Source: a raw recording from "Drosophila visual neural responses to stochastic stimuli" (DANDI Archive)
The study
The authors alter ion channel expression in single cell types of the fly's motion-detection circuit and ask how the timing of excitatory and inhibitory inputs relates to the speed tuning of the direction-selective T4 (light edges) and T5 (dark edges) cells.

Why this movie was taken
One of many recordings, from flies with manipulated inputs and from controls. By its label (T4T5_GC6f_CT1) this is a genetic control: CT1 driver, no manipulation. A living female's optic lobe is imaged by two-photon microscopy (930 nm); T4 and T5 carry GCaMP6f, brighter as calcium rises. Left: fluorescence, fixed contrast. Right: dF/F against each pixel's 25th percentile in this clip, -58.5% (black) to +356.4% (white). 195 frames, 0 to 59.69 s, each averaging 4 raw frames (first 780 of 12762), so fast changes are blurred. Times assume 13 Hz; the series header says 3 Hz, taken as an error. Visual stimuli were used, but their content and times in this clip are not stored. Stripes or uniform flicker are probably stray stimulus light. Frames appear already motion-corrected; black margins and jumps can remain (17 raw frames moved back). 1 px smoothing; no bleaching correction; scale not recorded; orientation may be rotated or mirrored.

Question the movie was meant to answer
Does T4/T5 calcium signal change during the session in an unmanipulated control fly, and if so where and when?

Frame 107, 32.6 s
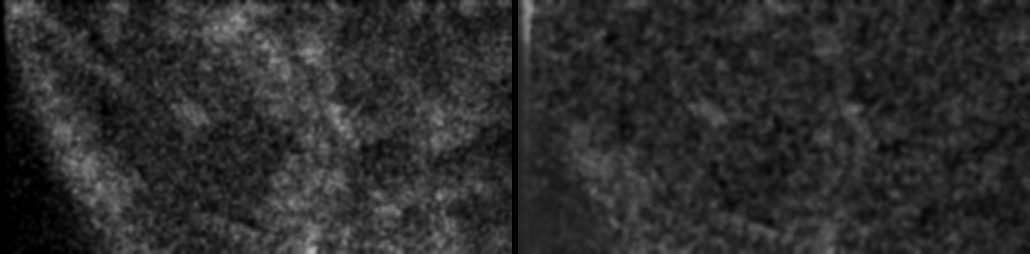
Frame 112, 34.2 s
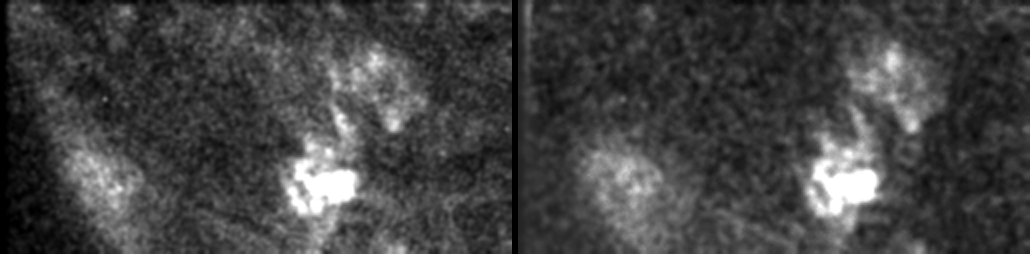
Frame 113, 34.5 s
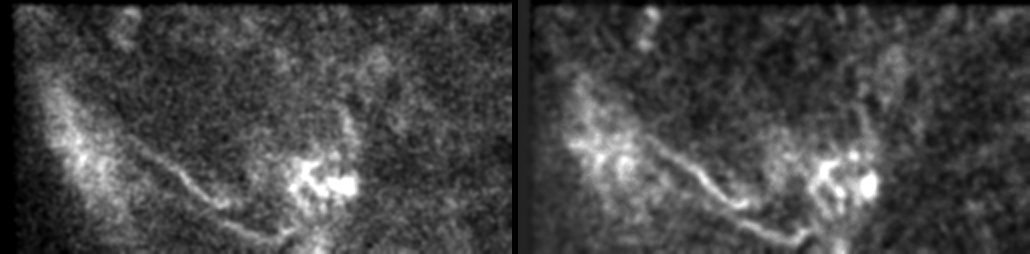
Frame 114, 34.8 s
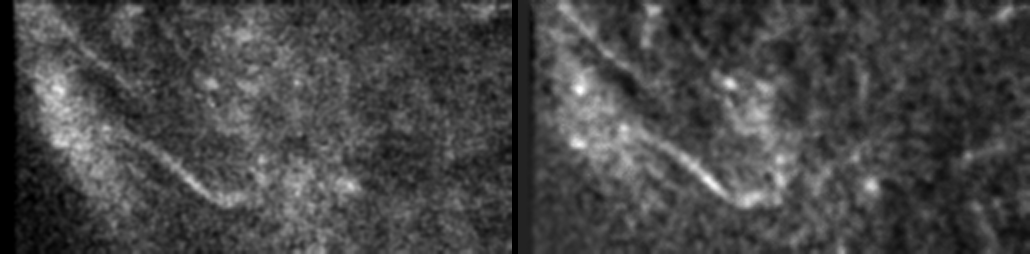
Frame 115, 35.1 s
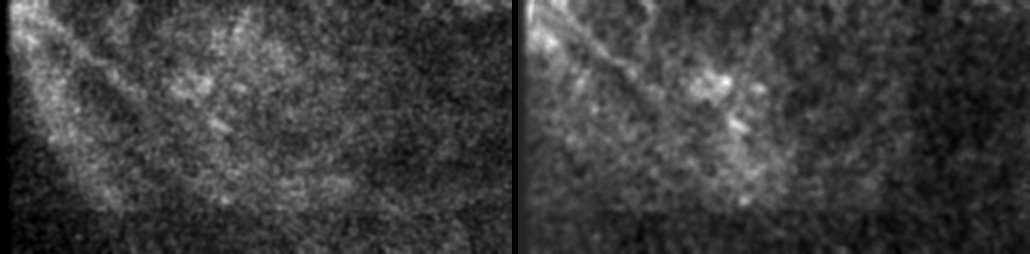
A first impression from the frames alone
T4/T5 sites light weakly 1 to 1.5 s before the light rises, about 24.6 s apart. Seen: at 32.0-32.6 s the lower edge band and a spot between the bands rise weakly together, with short streaks near the oblique band. The spot lies almost where the 11.7 s cluster was. At 56.6-56.9 s nearly the same edge-band stretch, which is also the one strongly active at 34.2 s, glows again. Stray light starts to climb only at about 33.5 and 58 s, so the lead is similar both times and the two signals are spaced like the light rises. Only a thin strand stands out at the equivalent time before the first rise (7.7-8.0 s). Inference: a luminance-balanced stimulus phase (for example a moving pattern) may precede the light edge and drive these cells without changing total stray light. Spontaneous activity in the same connected cells, or a small focal shift, is the alternative.

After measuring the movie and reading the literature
Motion cells respond before stray light climbs steeply
In three of six flies, weak calcium signals in the fly's motion-sensing cells start in the same movie frame, about a second before stray stimulus light climbs steeply, so something in the display most likely drove them; a light edge just entering the screen is the likeliest cause but was not tested.

T4 and T5 cells report moving edges, T4 light and T5 dark. The first reader saw weak local glows about a second before stray light climbed, and suggested a hidden, luminance-balanced stimulus phase.

What cannot be tested comes first: the stimulus log, receptive fields and later cycles are not available, so the cause remains inferred. One argument that I had relied on failed: rises are not consistently shorter than falls, so durations do not show that a light edge starts early.

The glows are real at 2 of 3 rises. After local background subtraction the lower edge band reaches z 5.4 before the second rise and 7.7 before the third, against a quiet maximum of 1.9, while the upper band stays flat. Before the first rise it reaches only 2.4. The spot between the bands glows before the second rise but not clearly before the third. Streak sites also light at 54.2-54.8 s, so part of the listed activity is not tied to the rise. Alignment shifts do not explain the onset.

The signal is most likely stimulus-locked. Sustained local activity begins in frames 106 and 185 in this fly, and in exactly these frames in 2 of 5 other flies, one of the same genotype and one with Mi4 RNAi. The other 3 start later, nearer the light climb. A pooled shift test over four other flies gives p = 0.002 before the third rise, but 0.08 before the second and 0.03 before the first; the frame match is stronger evidence than the pooled test.

The responding site prefers light: it answers both light rises and neither fall in this fly and in rec_15983244, as T4 should. The main wave then runs down the band at 12-13 s and up it at 33.8-35.4 s, like light edges of opposite direction.

The likeliest trigger, about 60%, is the light edge appearing where the fly sees it but the objective hardly does. A faint early foot in the dark corner, 42 to 51 and 41 to 49 units, fits this but could be scattered fluorescence; in cell-poor regions of two other flies clear light comes only at 33.2 s. A separate balanced pattern stays possible, about 25%. Against simple edge passage, the early signal sits where the main wave arrives almost 2 s later.

Four-frame averaging cannot create a four-frame lead. The source paper could not be opened. The nearest work opened uses the same kind of edges to find T4/T5 terminals, and T4 is known to respond to local light pulses. What is left is a caution about using stray light as a stimulus clock.

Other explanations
1. A separate, luminance-balanced stimulus phase before the edge (first reader): about 25%. For: exact frame-locking in 3 flies while clear light is still absent in cell-poor regions. Against: no evidence of such a pattern; the weak foot already allows an edge; the site prefers light rises.
2. Spontaneous activity: about 10%. For: this fly does fire outside the window (frames 3, 178-179); pooled circular-shift test over 4 other flies is only p = 0.08 before the second rise and 0.03 before the first. Against: p = 0.002 before the third, identical onset frames in 3 flies.
3. Focus or lateral shift: about 3%. Against: upper edge band flat, shifts constant.
4. Stray light itself: about 2%. Against: focal, survives local background subtraction.

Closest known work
PMC13211874 (opened at passages) is nearest: T4/T5 recordings always start with ON and OFF edges in four directions at 20 deg/s, used to pick T4 and T5 terminals. Same: cells and probable stimulus kind. Differs: other laboratory and screen; nothing on edge entry or stray-light timing in the passages read.
PMC5582866 (opened at passages): T4 is ON- and T5 OFF-selective, direction selectivity about 0.8, and both respond to local light pulses. Same: an appearing light can drive T4. Differs: no wide-edge entry.
Left as new: only the timing detail that calcium leads steep stray light by 1.2-1.5 s in 3 of 6 flies, which is of technical interest. PMC8371135, PMC7069908 and PMC7515906 were seen in searches, not opened.

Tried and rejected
Rise/fall duration argument for an early edge start: rejected by a check. Hinge fits to the dark corner (8.3, 33.2, 57.2 s) favour the steep climb, so threshold crossings and foot means are given too. Tile counts in a check were not stray-subtracted; replaced by a check. Dark-pixel background rejected as a light clock in rec_15983244 and rec_15983043 (diffuse fluorescence). In cell-poor regions clear light (over 6%) starts at 33.2 s in rec_15982587 and rec_15983107, so I do not claim that light and calcium start together.
PROCESSING: averaging 4 raw frames blurs by 0.31 s and cannot make a lead of about four frames, but limits synchrony to one frame. I used the fluorescence panel, so the dF/F baseline is not involved. Moved frames and black margins were cropped or masked. The excerpt (780 of 12762 raw frames) holds only 3 rises, the third incomplete, so repeat counts are low.

